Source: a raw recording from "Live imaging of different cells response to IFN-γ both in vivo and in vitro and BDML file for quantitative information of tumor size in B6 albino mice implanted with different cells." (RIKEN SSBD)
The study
Mouse tumour lines carry an interferon sensing probe, in which IFN-γ-responsive elements drive an mCherry-Akaluc fusion; it is imaged in culture and in tumour-bearing mice. Cohorts were imaged repeatedly on successive days, so movies of one cohort are not independent replicates.

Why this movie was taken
It is one session of a day-by-day series, 3 days after subcutaneous implantation of BrafV600E melanoma cells (GAS reporter) in B6 albino mice. Upper row: parental (left) and Gnaq-/- (right) cells; lower row: Ifngr1-/- (left) and Gnaq-/- Ifngr1-/- (right). Sides are inferred, probably three positions each; knockouts are in the implanted cells, not the hosts. Left panel: lit reference image, where strong luminescence can show. Right: luminescence of the same field (black-red-yellow-white, square-root scale), baseline-subtracted, lightly smoothed, fixed contrast. 109 frames, 30 s apart, 0 to 54.2 min; frames 12-19 are black, filling a pause (5.0 to 9.6 min) when AkaLumine-HCl was probably injected intraperitoneally. Light needs substrate, so changes mainly reflect its supply, not new transcription; brightness also depends on tumour size and depth. Nominally 500 µm per pixel, unverified.

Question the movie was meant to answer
Where and when does luminescence appear, how does it change over the session, and does it differ among the four tumour genotypes?

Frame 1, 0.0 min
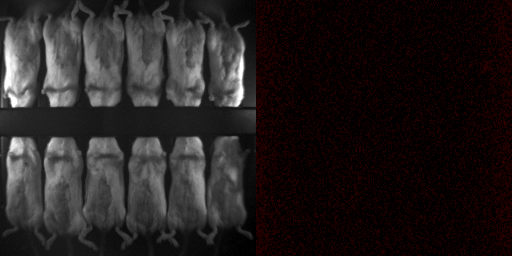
Twelve B6 albino mice, presumably anaesthetised, lie in two rows with their heads toward the central bar, each carrying melanoma cells implanted under the skin three days earlier. The tumour cells act as the sensor. IFN-γ released by host immune cells, at this early stage probably NK cells and some T cells, binds the IFNGR1/IFNGR2 receptor. JAK1 and JAK2 then phosphorylate STAT1, whose dimers bind GAS elements and drive mCherry-Akaluc. Ifngr1-/- tumour cells should lose this response even though their hosts can still make and sense IFN-γ, so they reveal receptor-independent reporter expression. The Gnaq-/- cells test whether losing Gαq changes the response, and the double knockout asks whether any such effect needs the receptor.

Akaluc emits only while oxidising AkaLumine, using ATP and oxygen, so the session will show substrate reaching enzyme that the cells have already made. At present the luminescence panel holds little but scattered noise, except for an extremely faint patch on the flank of the outermost Gnaq-/- mouse, which does stand clear of that noise. It could be Akaluc using substrate left from an earlier session, or a lingering glow of skin or fur after room light. The darkness elsewhere fits tumours without substrate; it does not show that IFN-γ signalling or Akaluc is absent.

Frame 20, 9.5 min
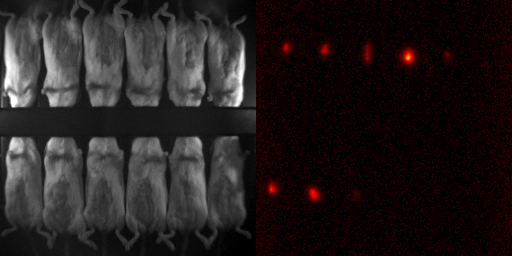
AkaLumine has evidently reached the tumours, and cells that already contained Akaluc are now oxidising it. Apart from a fading trace over the third Gnaq-/- mouse, every animal was dark through 5.0 min, but discrete foci appear after the pause, on the same flank of each glowing mouse, as expected for implants. Absorption from the peritoneum into blood, then diffusion into cells, fits these minutes; transcription and translation of new reporter would usually take hours.

All three parental tumours glow, one stretched along the body axis, perhaps because the inoculum spread. Gnaq-/- tumours vary widely: one is the brightest of the cohort, about six times a parental tumour, one is faint, and the third is scarcely brighter than its trace before the pause, so no consistent Gnaq effect shows. Two Ifngr1-/- tumours are about two and three times as bright as the parental ones and the third is faint, whereas no double-knockout tumour is evident. If the side assignment is right, Akaluc in Ifngr1-/- cells reflects receptor-independent expression, possibly promoter leak or STAT1 activation by type I interferon. Tumour size and uneven substrate delivery could also produce these differences.

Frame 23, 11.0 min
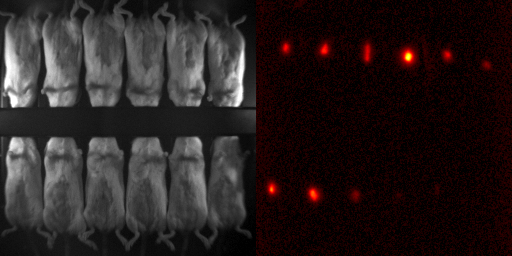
AkaLumine is still pouring into the tumours, and every established implant at least nearly doubles its light in these 1.5 min. Parental tumours rise two- to threefold, the brightest Gnaq-/- tumour and the two bright Ifngr1-/- tumours about twofold. The laggards rise proportionally faster: the second Gnaq-/- tumour gains almost ninefold and nears the dimmest parental tumour, the third becomes a clear focus, and the third Ifngr1-/- tumour gains more than fivefold. Much of the spread at 9.5 min therefore probably reflected when substrate arrived rather than Akaluc content. Later injection of the mice toward the far end of each row would explain much of this pattern, as would slower peritoneal absorption or poorer perfusion.

Two double-knockout tumours now show very faint foci, so their earlier apparent absence was at least partly a matter of timing; the third remains undetected. Low Akaluc, few surviving cells or late substrate could each keep them dim, so losing both genes cannot yet be credited. The weak streak beside the brightest Gnaq-/- tumour is probably its light scattering off the neighbouring mouse, not another tumour.

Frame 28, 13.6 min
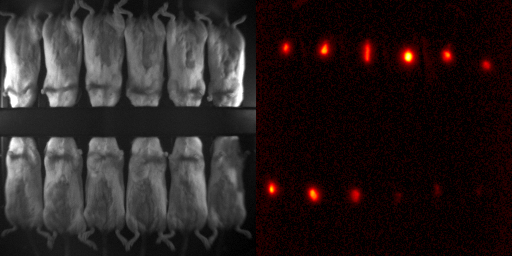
AkaLumine is still accumulating quickly in every tumour, and none has reached a plateau. Over these 2.5 min the parental tumours roughly double, the first two Ifngr1-/- tumours gain about half to two-thirds, and even the brightest Gnaq-/- tumour gains more than a third. The late starters climb most steeply: the second and third Gnaq-/- tumours and the third Ifngr1-/- tumour rise three- to fivefold, as expected if substrate is still spreading to Akaluc already present.

The first two double-knockout tumours rise nearly fourfold, and the third now shows a trace just above noise. If that trace is real, all twelve implants hold living cells with some Akaluc, since emission needs ATP. They remain many times dimmer than the other groups, and the square-root scale understates both that gap and the speed of filling. Late substrate is clearly part of the reason, because they are still filling, but the third Gnaq-/- tumour, also at its row's far end, has pulled well ahead. Low reporter content or fewer surviving cells probably contributes; Ifngr1 loss alone does not explain it, because Ifngr1-/- tumours glow strongly.

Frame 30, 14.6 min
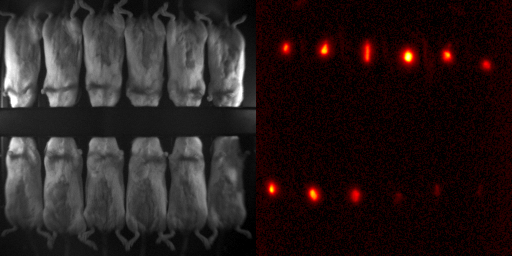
AkaLumine keeps accumulating in all four groups, and even within this minute most tumours brighten measurably. The parental tumours gain about a fifth, the first two Ifngr1-/- tumours about 15%, and the second and third Gnaq-/- and third Ifngr1-/- tumours about 30 to 40%. The brightest Gnaq-/- tumour gains only about 9%, so it is the nearest to its ceiling. Light that still depends on time in this way means that supply exceeds consumption and clearance and that Akaluc is not yet saturated in most implants, although AkaLumine saturates Akaluc-expressing cells at only about 20 µM in culture (PMC8803776).

The double-knockout tumours rise by roughly 30 to 60%, among the fastest proportional gains, and the trace in the third recurs at the same site, which makes a small living, Akaluc-containing implant more likely than noise. They therefore share in the filling, but from a much lower level. Delayed or poor delivery, fewer cells and less Akaluc per cell all remain possible.

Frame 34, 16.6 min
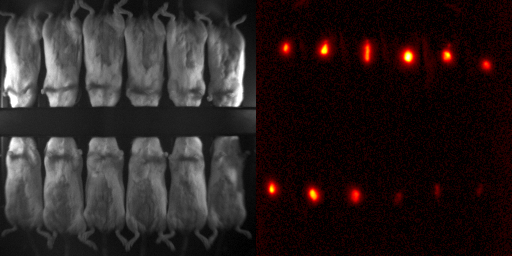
AkaLumine is still filling every tumour, and the increase is general rather than confined to the dim ones. Over these 2 min the parental tumours gain 30 to 40%, the first two Ifngr1-/- tumours about 20%, and the second and third Gnaq-/- and third Ifngr1-/- tumours 40 to 60%. The brightest Gnaq-/- tumour, which filled first, gains about 15%. The earlier a tumour lit up, the slower it now rises, which is what staggered arrival of the same substrate pulse would produce.

The double-knockout tumours gain half again, and the third about doubles at a site where it recurs throughout the interval, so all twelve implants very likely contain living cells with some Akaluc. Since light rises in all groups, substrate is still limiting widely and no brightness ranking is yet final. Late delivery thus contributes to the dimness of the double knockouts, but they still emit only a few per cent as much light as the other groups, leaving fewer cells or less Akaluc per cell as likely contributors.

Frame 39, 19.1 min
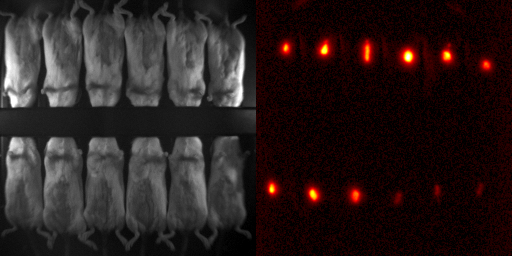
AkaLumine supply still exceeds its consumption and clearance, so all twelve tumours continue to brighten, though more slowly than before. Over these 2.5 min the parental tumours gain 20 to 25%, the first two Ifngr1-/- tumours about 14%, and the brightest Gnaq-/- tumour about 12%, reaching the top of the display range at its core. The second and third Gnaq-/- tumours gain 30 to 40% and the third Ifngr1-/- tumour about half, consistent with substrate still accumulating around existing Akaluc. No tumour is fading, so washout does not yet outpace delivery, probably because the peritoneum still acts as a depot.

The double knockouts rise at least as steeply: the first two by about 40 to 60% and the third by more than 80%, so it approaches the other two. Its earlier near-absence was therefore probably due largely to late substrate rather than to an exceptionally small implant. As the three converge at a low level, shared causes such as low Akaluc per cell or few surviving cells become more plausible, although without tumour size the movie cannot separate these.

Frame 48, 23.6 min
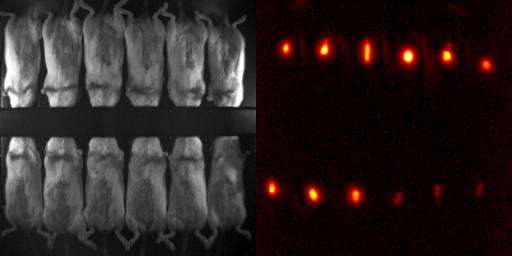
The tumours are approaching their maximum at different times as AkaLumine filling slows. Over these 4.5 min the brightest Gnaq-/- and first Ifngr1-/- tumours gain under 10% and are nearly flat at the end, whereas the parental, second Gnaq-/- and second Ifngr1-/- tumours still gain about 15 to 30%. The third Gnaq-/- tumour gains over a third and the third Ifngr1-/- tumour almost half, so these late tumours have not yet caught up with their own maximum. None fades, which suggests that the peritoneal depot and blood still replace what is lost.

The double-knockout tumours also keep rising, by roughly 30% in the second and 60% in the first and third, but they remain more than an order of magnitude below the other group averages. They fill on about the same schedule as the late third Gnaq-/- and third Ifngr1-/- tumours yet stay far dimmer, so delayed substrate alone looks a poor explanation. Less Akaluc per cell, fewer surviving cells or persistently weak perfusion remain possible. The strong Ifngr1-/- signal still means that brightness cannot be read simply as IFN-γ sensing.

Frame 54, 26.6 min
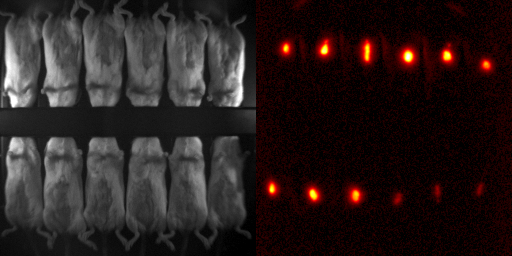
The early-filling tumours have reached their maximum while the late ones are still taking up AkaLumine. Over these 3 min the brightest Gnaq-/- tumour and the first two Ifngr1-/- tumours are flat, and the first two parental and second Gnaq-/- tumours gain about 5%. The elongated parental tumour and the third Gnaq-/- tumour still gain about 11 to 13%, and the third Ifngr1-/- tumour about 17%. For the flat tumours, supply now balances consumption and clearance, or Akaluc is close to saturation; washout is not yet detectable in any implant.

The double-knockout tumours are still rising too, the first by about a quarter, the second slightly and the third by about 16%, yet their average is roughly twentyfold or more below each other group. Late substrate therefore explains part of their dimness but not most of it, leaving less Akaluc per cell, fewer living cells or lasting poor perfusion. The nearly fourfold spread among the three Gnaq-/- tumours also remains, so it probably reflects implant size, depth, perfusion or Akaluc content as well as timing. With three mice per group and no measure of tumour size, the movie still shows no consistent effect of losing Gnaq alone.

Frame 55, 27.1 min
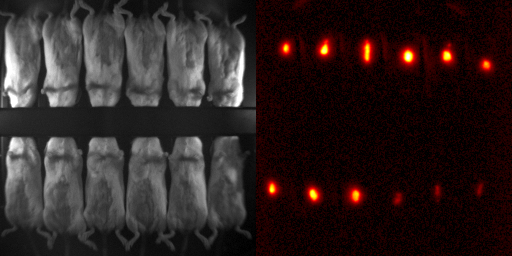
The tumours did not visibly change over these 30 s. Akaluc in all four groups is still emitting at its plateau, and every implant keeps its brightness and rank within flicker, including the three faint double-knockout tumours. The only noticeable difference is a slight shift in how the animals' coats are lit in the reference image, which says nothing about the reporter. The mice hold their posture, as expected under anaesthesia, so movement is not altering how the tumours face the camera.

Half a minute is too short to reveal slow AkaLumine washout or new GAS-driven reporter synthesis, so this interval mainly shows how steady the signal is from frame to frame. That steadiness supports treating the difference between Ifngr1-/- and double-knockout tumours as persistent, though not yet as a difference in Akaluc per cell.

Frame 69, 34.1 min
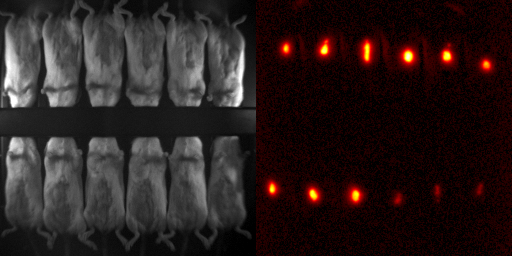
The tumours now begin to part company: some have passed their peak while others are still filling. Over these 7 min the first parental tumour loses about 10% and the brightest Gnaq-/- tumour, the second parental and the second Ifngr1-/- tumour about 5%, so AkaLumine clearance is probably starting to outpace delivery there. Meanwhile the elongated parental and third Gnaq-/- tumours gain about 9% and the third Ifngr1-/- tumour about a fifth, showing that substrate still reaches the late implants. Opposite trends in the same frames rule out a shared camera drift as the cause. The double knockouts crest and stay faint, extending the evidence that their dimness is not simply a delay.

The implants keep their shapes. One parental tumour stays elongated along the body, another has a short extension toward the tail, and the second Gnaq-/- tumour has a weak satellite on its tailward side. Because these features persist, they probably mark where living, Akaluc-containing cells sit, perhaps left along the needle track, rather than substrate moving through tissue. Scatter through skin or fur could contribute, and three days is probably too early to assume invasion.

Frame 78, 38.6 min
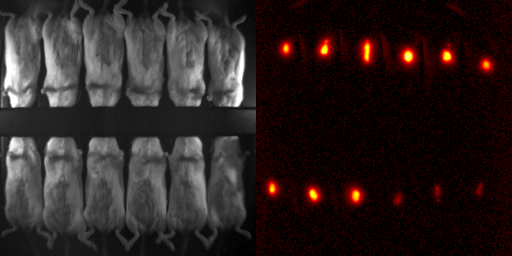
AkaLumine clearance is now visible in several implants. Over these 4.5 min the brightest Gnaq-/- tumour loses about 12%, mostly within about 2 min, and the first double-knockout focus about a quarter. The first Ifngr1-/- and third double-knockout tumours lose about 9%, and the second parental tumour about 6%. The other tumours hold within a few per cent, except that the third Ifngr1-/- tumour dips by about a tenth before partly recovering. Such abrupt steps are faster than gradual clearance should be, so small changes in perfusion, breathing or tissue above the tumour probably add to it, although the mice show no measurable shift.

About 29 min after light first appeared, the cells evidently still have enough substrate, ATP and oxygen for strong emission. New GAS-driven Akaluc could be replacing enzyme that is lost, but this signal cannot reveal that turnover. The faint streaks along flanks facing bright tumours, and beyond the hind feet of that row, keep their places. The streak beside the brightest Gnaq-/- tumour weakens along with it, as expected for its light scattered off the neighbouring mouse rather than spread of melanoma cells; near-side glow on dark neighbours is known from other Akaluc mice (PMC10533401).

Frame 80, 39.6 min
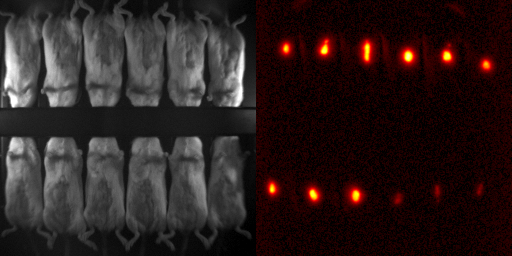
The tumours change little over this minute, as expected for a process as slow as AkaLumine clearance. The parental tumours, the second and third Gnaq-/- tumours and the first two Ifngr1-/- tumours hold steady, the brightest Gnaq-/- tumour eases by about 2%, and the third Ifngr1-/- tumour regains what it lost in its brief dip. That recovery shows the dip was not loss of cells, enzyme or substrate, and more probably a passing change in perfusion or in the tissue covering the tumour. The three double-knockout foci stay faint and steady.

The mice remain still apart from uneven lighting of their coats, so gross posture is not altering the signal. Substrate, ATP and oxygen remain sufficient for bright emission in these implants. One minute is too short to reveal slow clearance or new GAS-driven Akaluc synthesis, so this interval shows neither whether the earlier fading will continue nor whether the steady tumours are held by enzyme saturation or balanced supply.

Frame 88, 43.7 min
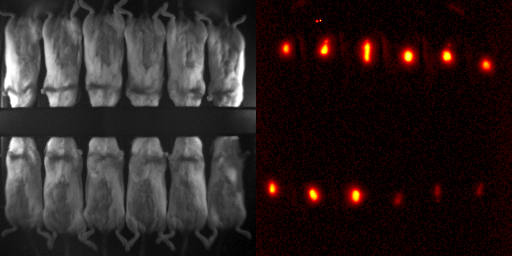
AkaLumine clearance outpaces supply in more of the implants over these 4 min. The first two parental tumours and the brightest Gnaq-/- tumour each lose about 10%, as do the second and third double-knockout foci, while the second Gnaq-/- and second Ifngr1-/- tumours lose a few per cent. The third Gnaq-/- tumour is flat, and the third Ifngr1-/- tumour gains about 9%, probably because it received substrate late. By total light the brightest Gnaq-/- tumour has fallen level with the elongated parental one, so brightness order depends on when it is read. Serum AkaLumine halves in about 40 min in other work (PMC4911627), which makes fading at this stage expected.

The pair of tiny bright points beyond the hind feet of the second parental mouse is probably a cosmic-ray hit on the detector, not melanoma cells: it lies off the body, is sharper than light scattered through skin, and was absent 30 s earlier. Cells could neither spread nor make new Akaluc that quickly. The implants therefore remain the only convincing sources of reporter light.

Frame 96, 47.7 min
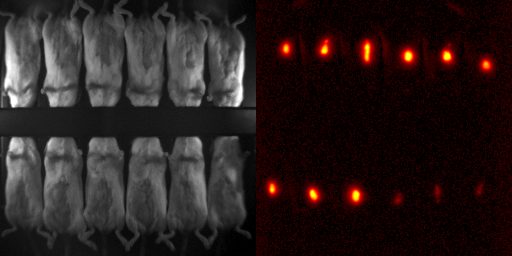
AkaLumine is washing out of most implants, so their Akaluc emits less although the enzyme itself need not have changed. Over these 4 min the brightest Gnaq-/- tumour loses about 13%, the second and elongated parental tumours and the first Ifngr1-/- tumour about 10%, and the second Gnaq-/- and second Ifngr1-/- tumours about 5%. The third Gnaq-/- and third Ifngr1-/- tumours, which filled late, are still flat. The first parental tumour rises by about 14% after an earlier fall; it has wavered up and down for several minutes, perhaps with breathing or perfusion, so its trend is less certain.

The double-knockout foci fade as well, the first by nearly a fifth and the third by about a tenth, so they follow the same course as the brighter tumours at a far lower level. That lasting difference could still reflect fewer living cells, less Akaluc per cell or poorer perfusion. The paired points beyond the second parental mouse's feet were gone within 30 s and did not return, which strengthens the cosmic-ray reading and rules out a stable group of melanoma cells there.

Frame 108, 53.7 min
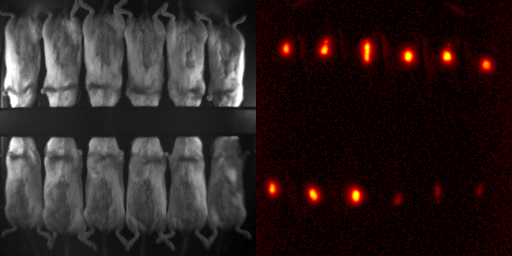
AkaLumine washout continues in most tumours over these last 6 min. The first two parental tumours lose about 15%, the brightest Gnaq-/- tumour about 10%, the first two Ifngr1-/- tumours 7 to 8% and the third double-knockout focus about a fifth, while the third Gnaq-/- and third Ifngr1-/- tumours hold. Compared with their maxima, the brightest Gnaq-/- and the first and third double-knockout tumours are down by about 40%, the second parental tumour by about 35%, and others by 10 to 25%; only the two late tumours keep nearly all their light. Fading that differs so much between implants points to local supply, clearance and perfusion, though changing ATP, oxygen or enzyme could contribute.

Across the session, light came almost wholly from the implants, filled for about 15 to 35 min after the pause, peaked at different times and then mostly declined. Parental, Gnaq-/- and Ifngr1-/- tumours overlap, with nearly equal group averages now, while double-knockout tumours are nearly thirtyfold dimmer. Neither single loss clearly lowers the signal, so the dim double knockouts might reflect a combined effect. Differences between cell lines in reporter integration, basal promoter activity or engraftment are at least as plausible, as is a wrong side assignment. Without tumour size or a constitutive reporter, this session cannot show that IFN-γ sensing differs among genotypes.

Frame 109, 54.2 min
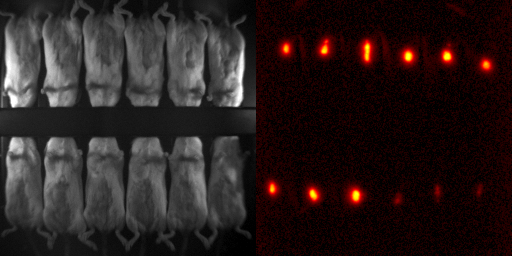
The tumours did not measurably change over these last 30 s, because AkaLumine clearance is too slow to show in one frame step. The parental, Gnaq-/- and Ifngr1-/- implants keep their brightness and shape, and the small differences in the double-knockout foci are no larger than their usual flicker. The session nevertheless ends with washout under way in most implants, so it captures filling, the peak and the start of clearance. Because the light has fallen, Akaluc is probably no longer saturated in the fading tumours, if it ever was, and a single late reading would underestimate them relative to the late-filling third Gnaq-/- and third Ifngr1-/- tumours.

The weak streaks along the flanks stay in the same places in both frames, and the one beside the brightest Gnaq-/- tumour is much fainter than at that tumour's peak. Scattered tumour light explains this better than melanoma cells. Separating IFN-γ-driven Akaluc from basal expression or cell number would need each tumour's peak light together with tumour size, a constitutive reporter or IFN-γ blockade.

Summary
Melanoma cells carry a reporter in which IFN-γ, acting through its receptor, JAK1/2 and STAT1, should drive mCherry-Akaluc. Akaluc emits only while living cells supply ATP and oxygen and AkaLumine is present, so the session mainly follows substrate reaching existing enzyme. The tumours were dark through 5.0 min, apart from a fading trace at the third Gnaq-/- site. By about 9.5 min, after the pause, discrete implants glowed on the flank, too soon to need new transcription.

Every implant then brightened for many minutes. Most reached only about a fifth to a half of their maximum by 14.6 min and peaked between about 25 and 33 min; the elongated parental, third Gnaq-/- and third Ifngr1-/- tumours peaked after 40 min. Most then faded. By the end the brightest Gnaq-/- tumour and the first and third double-knockout tumours had lost about 40%, the second parental tumour 35%, and most others 10 to 25%, while the third Gnaq-/- and third Ifngr1-/- tumours had lost almost nothing. This fits AkaLumine clearance overtaking supply; its serum half-life is about 40 min in other work (PMC4911627). The brightest and dimmest Gnaq-/- tumours went from nearly fourfold apart at 26.6 min to twofold apart at the end.

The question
The movie answers where and when clearly. Light came from the implants, appeared between 5.0 and 9.5 min, rose until about 25 to 33 min in most tumours and then declined at different rates. Faint streaks elsewhere rise and fall with the nearest bright tumour and are probably scatter.

It answers the genotype question only partly. Parental, Gnaq-/- and Ifngr1-/- tumours overlap, whereas all three double-knockout tumours stay far dimmer, with a group average 20 to 30 times lower from 26.6 min onward. Thus Ifngr1 loss goes with much less light in Gnaq-/- cells but not in Gnaq-intact cells. In another cohort's day-3 session, whose layout is also inferred, the presumed double knockouts are again the dimmest group, but only about three- to fourfold. Side assignment is inferred, groups probably hold three mice each, and tumour size, depth and perfusion are unknown, so the movie does not show whether IFN-γ sensing differs.

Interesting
1. Ifngr1-/- tumours glow about as strongly as parental ones. The cells may express Akaluc without IFN-γ receptor signalling, through promoter leak or type I interferon acting on STAT1. The brightness is clear; the cause is uncertain. Normalise to a constitutive second luciferase, and block IFN-γ or IFNAR1.

2. Double-knockout tumours are dim although neither single loss clearly lowers the signal. They fill and fade on a schedule like the others, so late substrate cannot explain most of the gap. Gαq and IFN-γ receptor loss might combine to reduce survival or reporter expression, but clonal differences are at least as likely. Confidence in an interaction is low. Count tumour cells, measure Akaluc per cell in lysates, use independent clones and restore each gene.

3. Individual tumours fill, peak and fade at different times, so brightness order changes during the session: the brightest Gnaq-/- tumour led at 26.6 min but was overtaken by the elongated parental and third Ifngr1-/- tumours by the end. Perfusion, peritoneal absorption or injection order could explain this. The staggered rise and fall is well supported; its cause is not. Compare peak light rather than one time point, inject intravenously at recorded times, randomise positions and image longer alongside a perfusion dye.

